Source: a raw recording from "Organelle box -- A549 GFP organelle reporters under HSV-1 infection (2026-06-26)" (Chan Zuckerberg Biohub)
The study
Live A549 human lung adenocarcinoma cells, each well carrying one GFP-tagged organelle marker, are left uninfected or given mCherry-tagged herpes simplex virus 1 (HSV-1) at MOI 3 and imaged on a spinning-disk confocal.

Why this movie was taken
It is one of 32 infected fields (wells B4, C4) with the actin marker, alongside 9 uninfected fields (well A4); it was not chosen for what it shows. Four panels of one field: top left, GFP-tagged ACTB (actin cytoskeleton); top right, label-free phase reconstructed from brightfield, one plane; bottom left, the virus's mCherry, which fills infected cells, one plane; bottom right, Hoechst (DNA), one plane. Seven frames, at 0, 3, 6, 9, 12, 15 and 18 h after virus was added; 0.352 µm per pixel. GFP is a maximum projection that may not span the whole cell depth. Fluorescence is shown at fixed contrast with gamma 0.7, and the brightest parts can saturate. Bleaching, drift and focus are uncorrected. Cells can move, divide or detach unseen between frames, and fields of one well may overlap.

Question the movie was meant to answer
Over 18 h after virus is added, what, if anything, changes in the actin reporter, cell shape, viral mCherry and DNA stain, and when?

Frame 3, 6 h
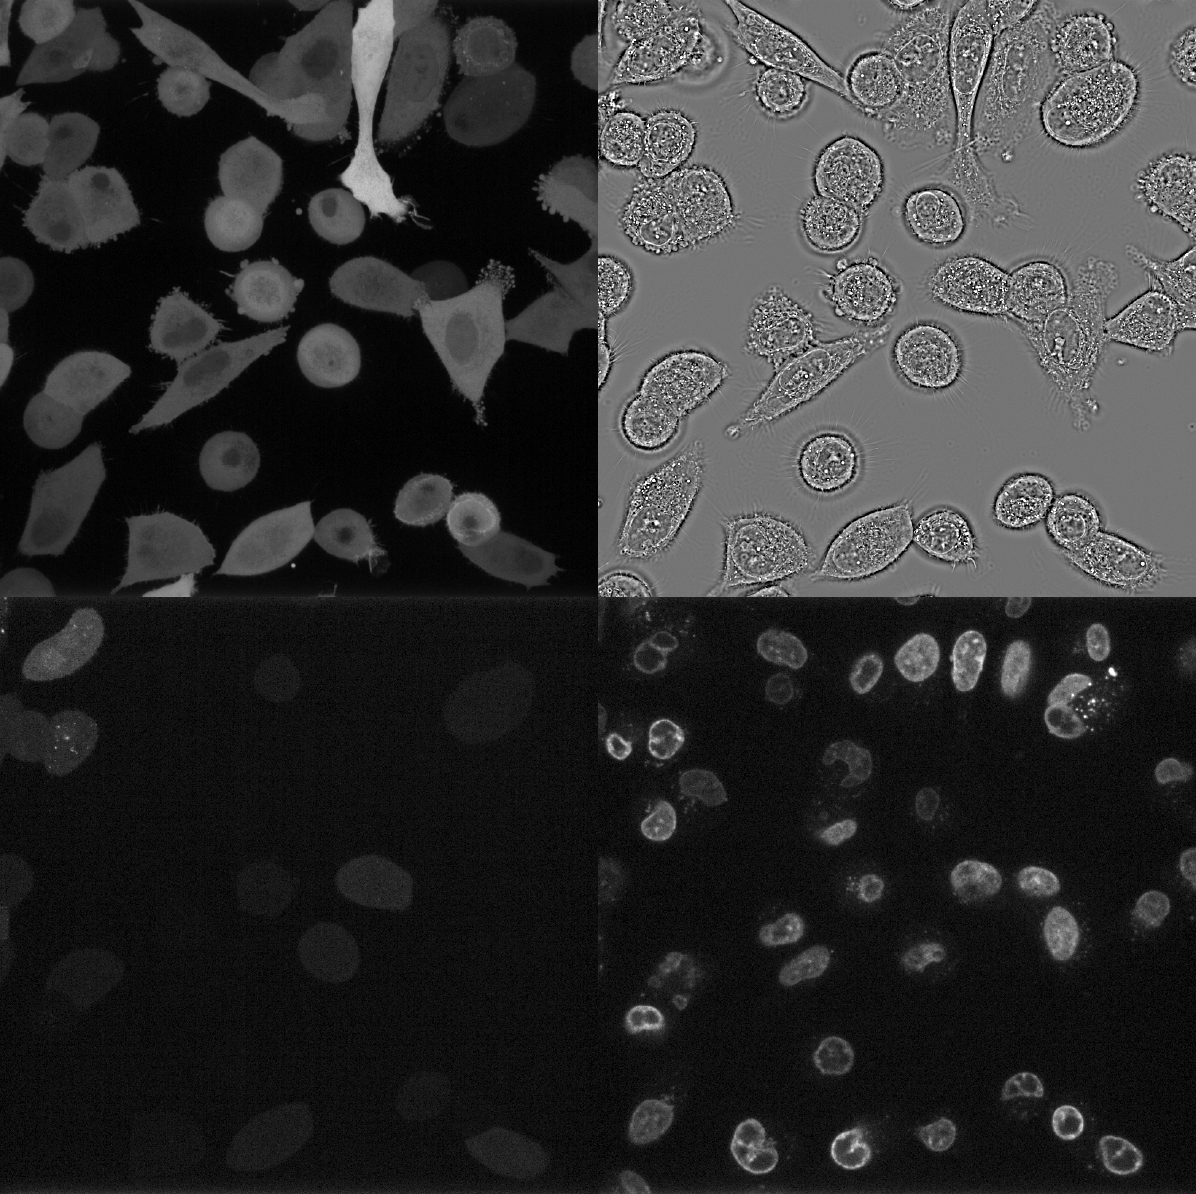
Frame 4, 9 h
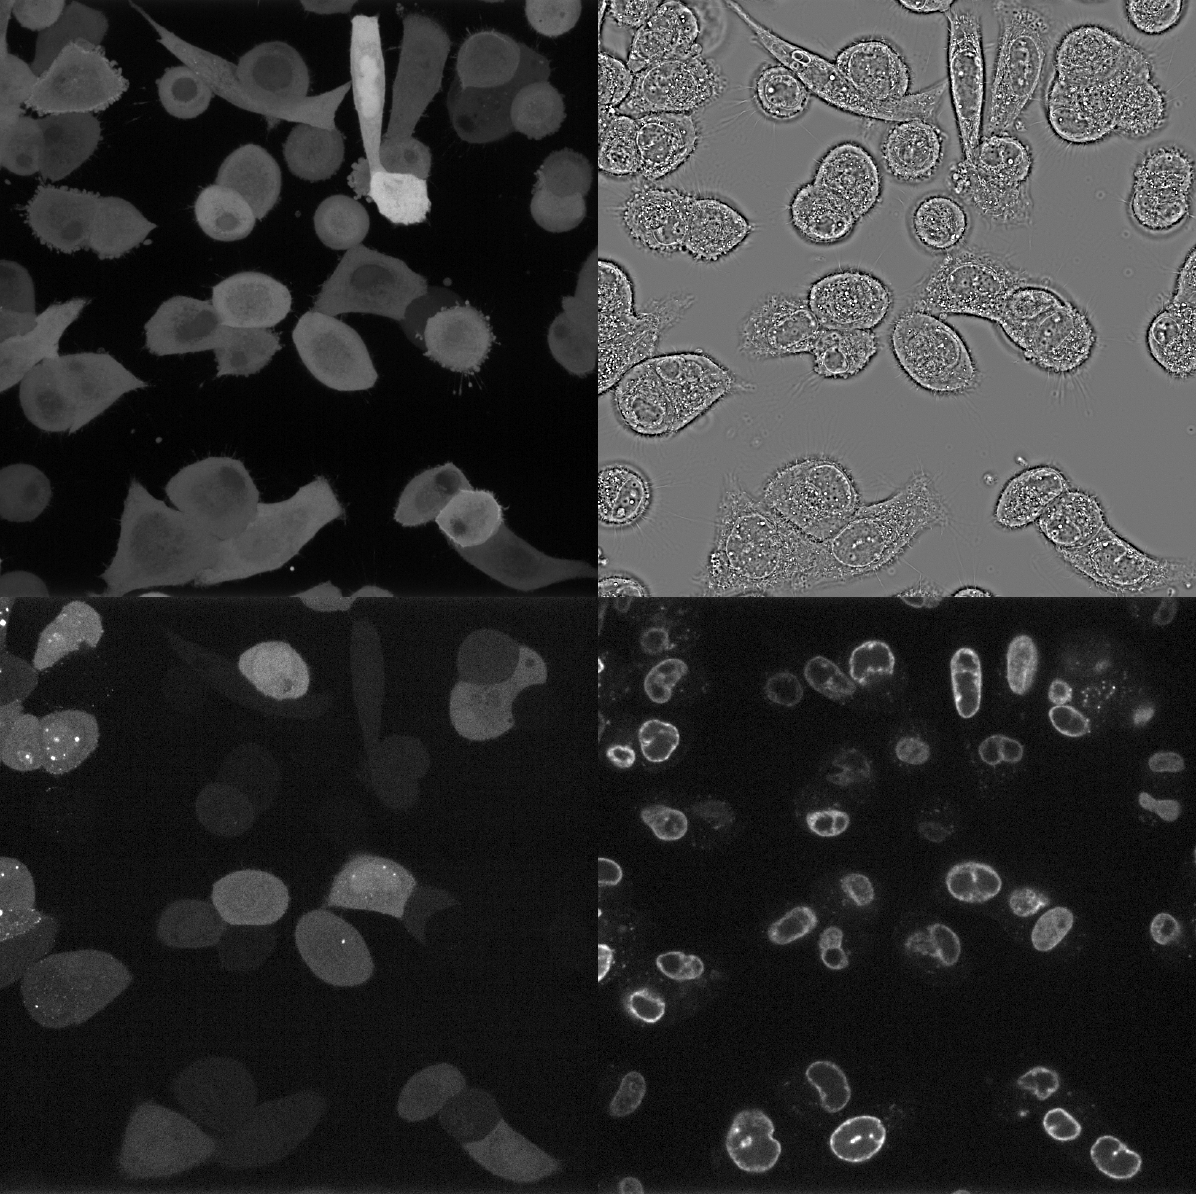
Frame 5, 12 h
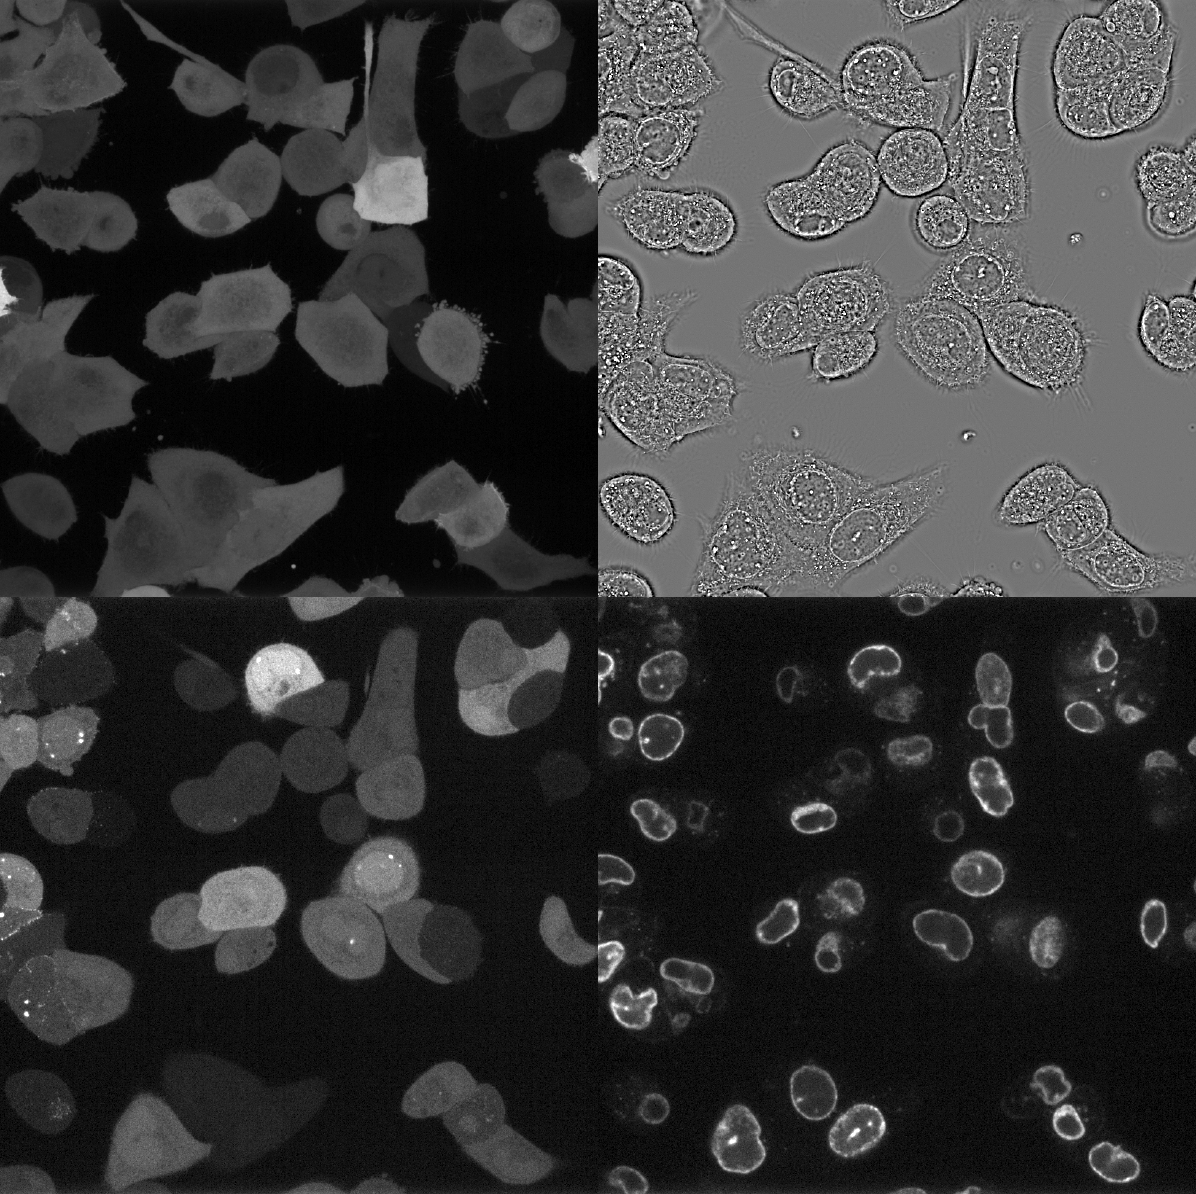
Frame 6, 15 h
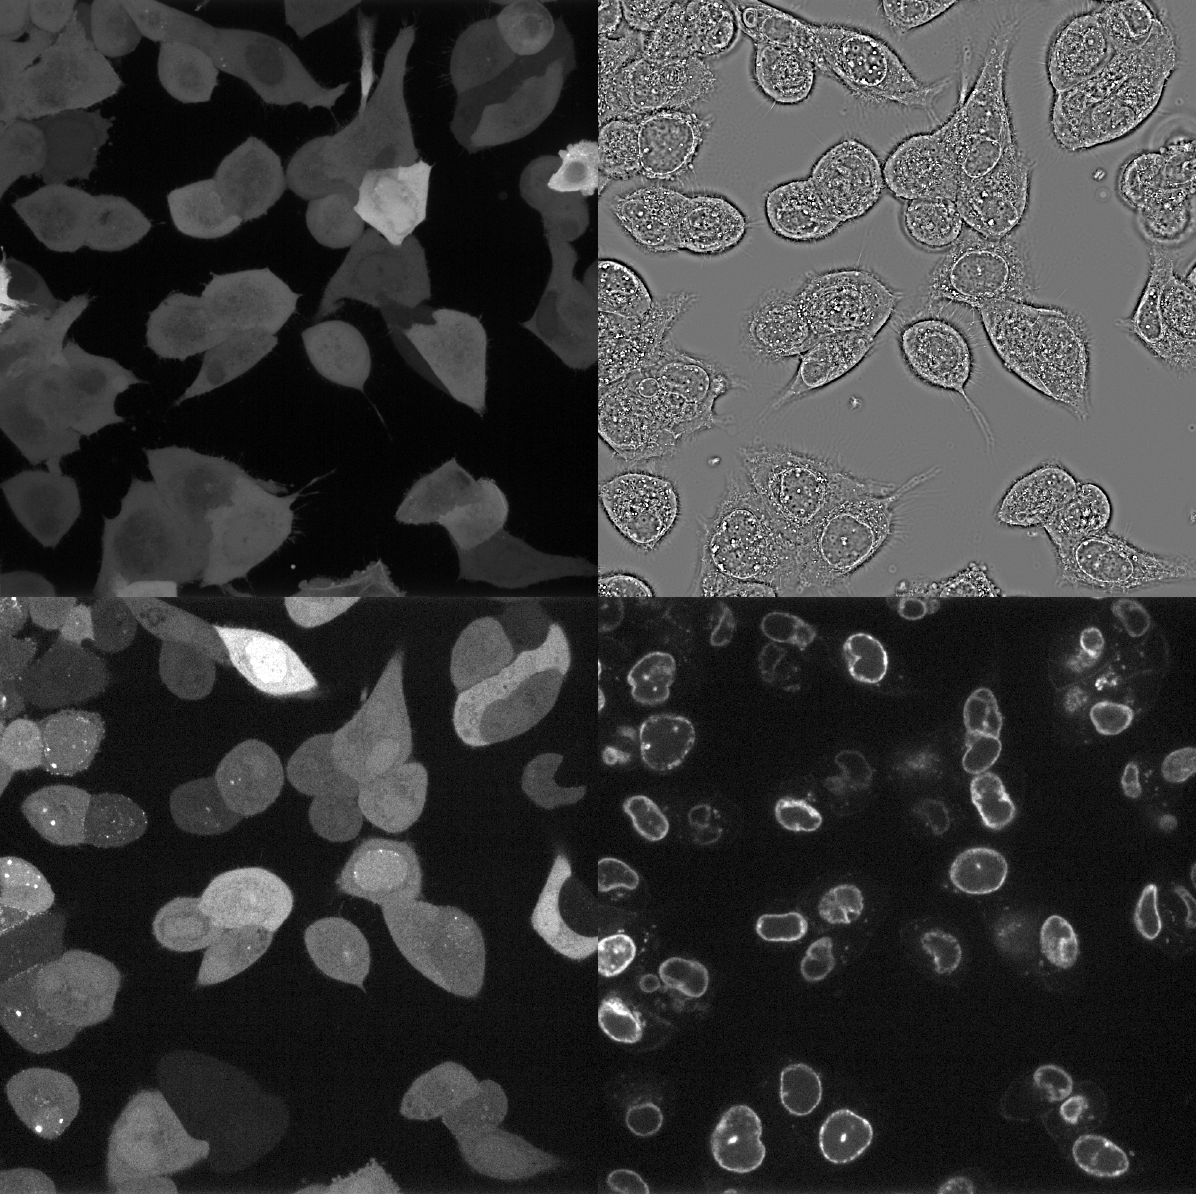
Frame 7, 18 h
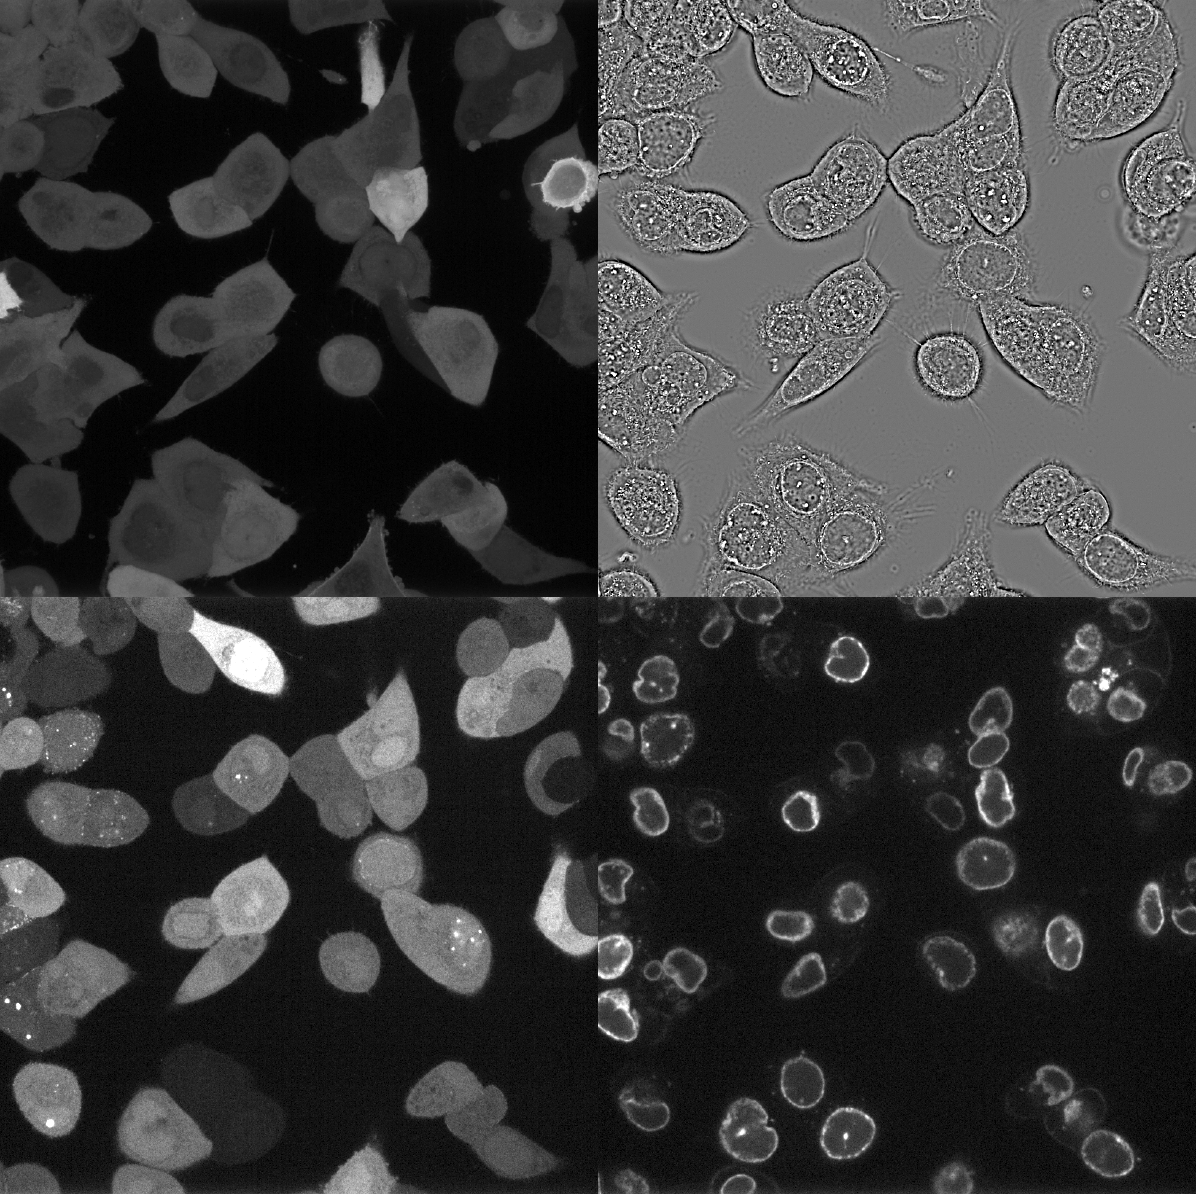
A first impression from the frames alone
A late cell repeats the round, express, re-spread order hours after the rest, as if timed by its own infection. Seen: this cell is spread at 6 h, when most neighbours have already contracted. It is a bleb-fringed ball without detectable mCherry at 9 h. At 12 h it has weak mCherry, a filled nucleus and partial re-spreading. At 15 h it is a flat triangle with more than tripled mCherry and a rimmed nucleus, and at 18 h it is a polygon with puncta. Inference: the order matches the field-wide one but is delayed by roughly 6 h. If it recurs, contraction is tied to each cell's own infection rather than to the moment inoculum was added, which argues against a medium-change artefact. It is one cell, and the ACTB-bright spindle became infected without rounding, so the sequence is not obligatory.

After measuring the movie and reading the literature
Infected cells usually round before virus marker shows
In 40 of 47 herpes-infected lung cells that rounded up, rounding was seen at least one 3-hour frame before the virus marker, and cells that lit up later tended to round later; 9 other tracked cells lit up without clear rounding.

What cannot be tested comes first: no mock-inoculated wells are described and viral expression was not blocked, so the cause of rounding is untested. The direct clock test, whether rounding is tighter relative to onset than to inoculation, was inconclusive (SD 1.8 against 2.2 h; ratio CI 0.63-1.05).

The single-cell story is real. The cell right of centre shrinks from about 1500 µm² at 0 h to about 1060 at 6 h and 420-530 at 9 h, a fringed ball with essentially no mCherry. mCherry is detectable at 12 h, rises four-fold (linearised) by 15 h, and DNA is clearly marginated by 18 h. Re-spreading stays below half the starting area, and the cell is about 3 h behind its field's median, not 6 h behind all others.

Across four infected movies from two wells, 56 tracked cells were usable. Nine expressed without clear rounding. In the 47 that rounded, later onset went with later rounding (rho 0.75, within-movie permutation p = 0.0001; 0.57-0.86 in each movie). Rounding came at least one frame before detectable mCherry in 40 of 47 and in the same frame in 7. None of 13 rounders with onset at 12 h or later had rounded at 3 h, against 11 of 15 with onset at 6 h. An automated measure agrees more weakly (0.55). Scoring was by one partly blinded reader.

Against a pure own-infection clock: 37 of 47 rounded by 6 h and none first rounded after 9 h, although onsets reach 15 h. Comparing positive and negative cells at 6 h shows no area difference. A hidden factor slowing both processes remains possible.

Uninfected fields gain GFP cover (0.49 to 0.86; 0.47 to 0.87, with one dip from 0.80 to 0.71 in A_4_6), while infected fields lose a third or more by 6 h.

Could the data format produce it? GFP is a maximum projection, and loss of the nuclear shadow depends on that, but focal rounding is also plain in phase. mCherry is one 8-bit plane, so onset means first detectable, and 3 h frames blur every lag. Neither readily creates the ordering across cells. Only tracked cells (60 of about 158 nuclei) were counted; lost cells may differ.

Contraction then re-spreading is known for vaccinia (PMC5425256), and variable HSV-1 onset is known (PMC5671993). What is left is the per-cell ordering in HSV-1, not found in the passages I read; the search was limited. Next: 10-15 min frames, a mock-inoculated well, and a block of viral expression.

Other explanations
1. Common cause (about 25%): cells slower in entry, virus dose or cell cycle do everything later, without rounding being a step of expression. Starting area, GFP, Hoechst and density predict neither time (|rho| below 0.13) and adjusting leaves 0.74; dose and cell cycle unmeasured.
2. Synchronous medium or handling response as main cause (about 8%): against, 8 of 13 late-onset rounders round at 9 h, and times are ordered by onset; uninfected fields do not contract. For, 37 of 47 rounded by 6 h, none first after 9 h, and no mock inoculation is described. A contribution is not excluded.
3. Imaging (about 5%): mCherry is one plane, so flat cells might hide it. Against: it was read inside nuclei seen in the matching Hoechst plane; 40 of 47 cells had rounded at least one frame before detectable mCherry.
4. Mitotic rounding (about 2%): interphase nuclei in Hoechst; only occasional mitotic balls by eye in controls.
5. Tracking or scoring error: watershed areas fail in overlaps; 4 of 60 tracks discarded; several kept scores are ambiguous (T5, T14, T23, T24), and T34 may end on the same cell as discarded T7.

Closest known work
Nearest: PMC5425256 (opened in passages): vaccinia makes HeLa cells contract and bleb, maximal about 3 h 40 min, then re-spread; contraction onset correlates with F11 expression by immunoblot. Same order of shape events; different virus, known viral driver, timing from infection. Left as new: the per-cell ordering of rounding and reporter onset for HSV-1 in A549.
PMC6249643 (opened in passages): vaccinia but not HSV-1 gave volume oscillations; HSV-1-GFP MOI 10 in HeLa, imaged at 0 then 8-16 h, CPE from 8-10 h. Early rounding could fall in that gap. No alignment to onset in passages read.
PMC5671993 (opened in passages): HSV-1 onset varies by more than 3 h between cells; shape not treated in passages read.
PMC5676043 (opened in passages): live HSV-1 reporter with size and roundness per cell, used to predict infection.
PMC10374626 (opened in passages): fixed infected cells; a subpopulation with higher viral expression is smaller and rounder than one at an earlier stage.
PMC5686157 and PMC10385634 (abstracts only): MCMV M25 needed for rounding; HSV-1 ICP4 and Rap1b.

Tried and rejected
- mCherry-positive against negative cells in the same frame, no tracking: no area difference at 6 h (458 against 446 µm², p = 0.33), shadow p = 0.2. At 9 h negative cells look more rounded by shadow (1.02 against 0.96, p = 0.006). Fits rounding before expression but cannot test it.
- Variance test: CI includes 1 with both onset definitions (0.63-1.05 and 0.64-1.05).
- Double threshold: 1 of 12 onset-12 h cells then rounds at 3 h; main-movie rho falls to 0.47.
- Automated shadow is imperfect: 10-30% of control nuclei also exceed its cut-off; control nuclei exceed the mCherry cut-off in 0-3 cases per frame, though onset required persistence.
- Near-circular objects were flagged in controls (at least 6 in some frames, mostly about 200 µm²); probably watershed fragments, not checked one by one.
- Watershed cohort areas are noisy: onset 15 h, n = 3, is 0.60 at 3 h and 0.91 at 6 h.
- First segmentation run gave no output; last search refused by quota.
- Not run: field-wide timing of DNA margination; second-round infection as the reason the focal cell is late.
- Corrected from the first draft: 56 valid tracks and 4 discarded (not 55 and 5).

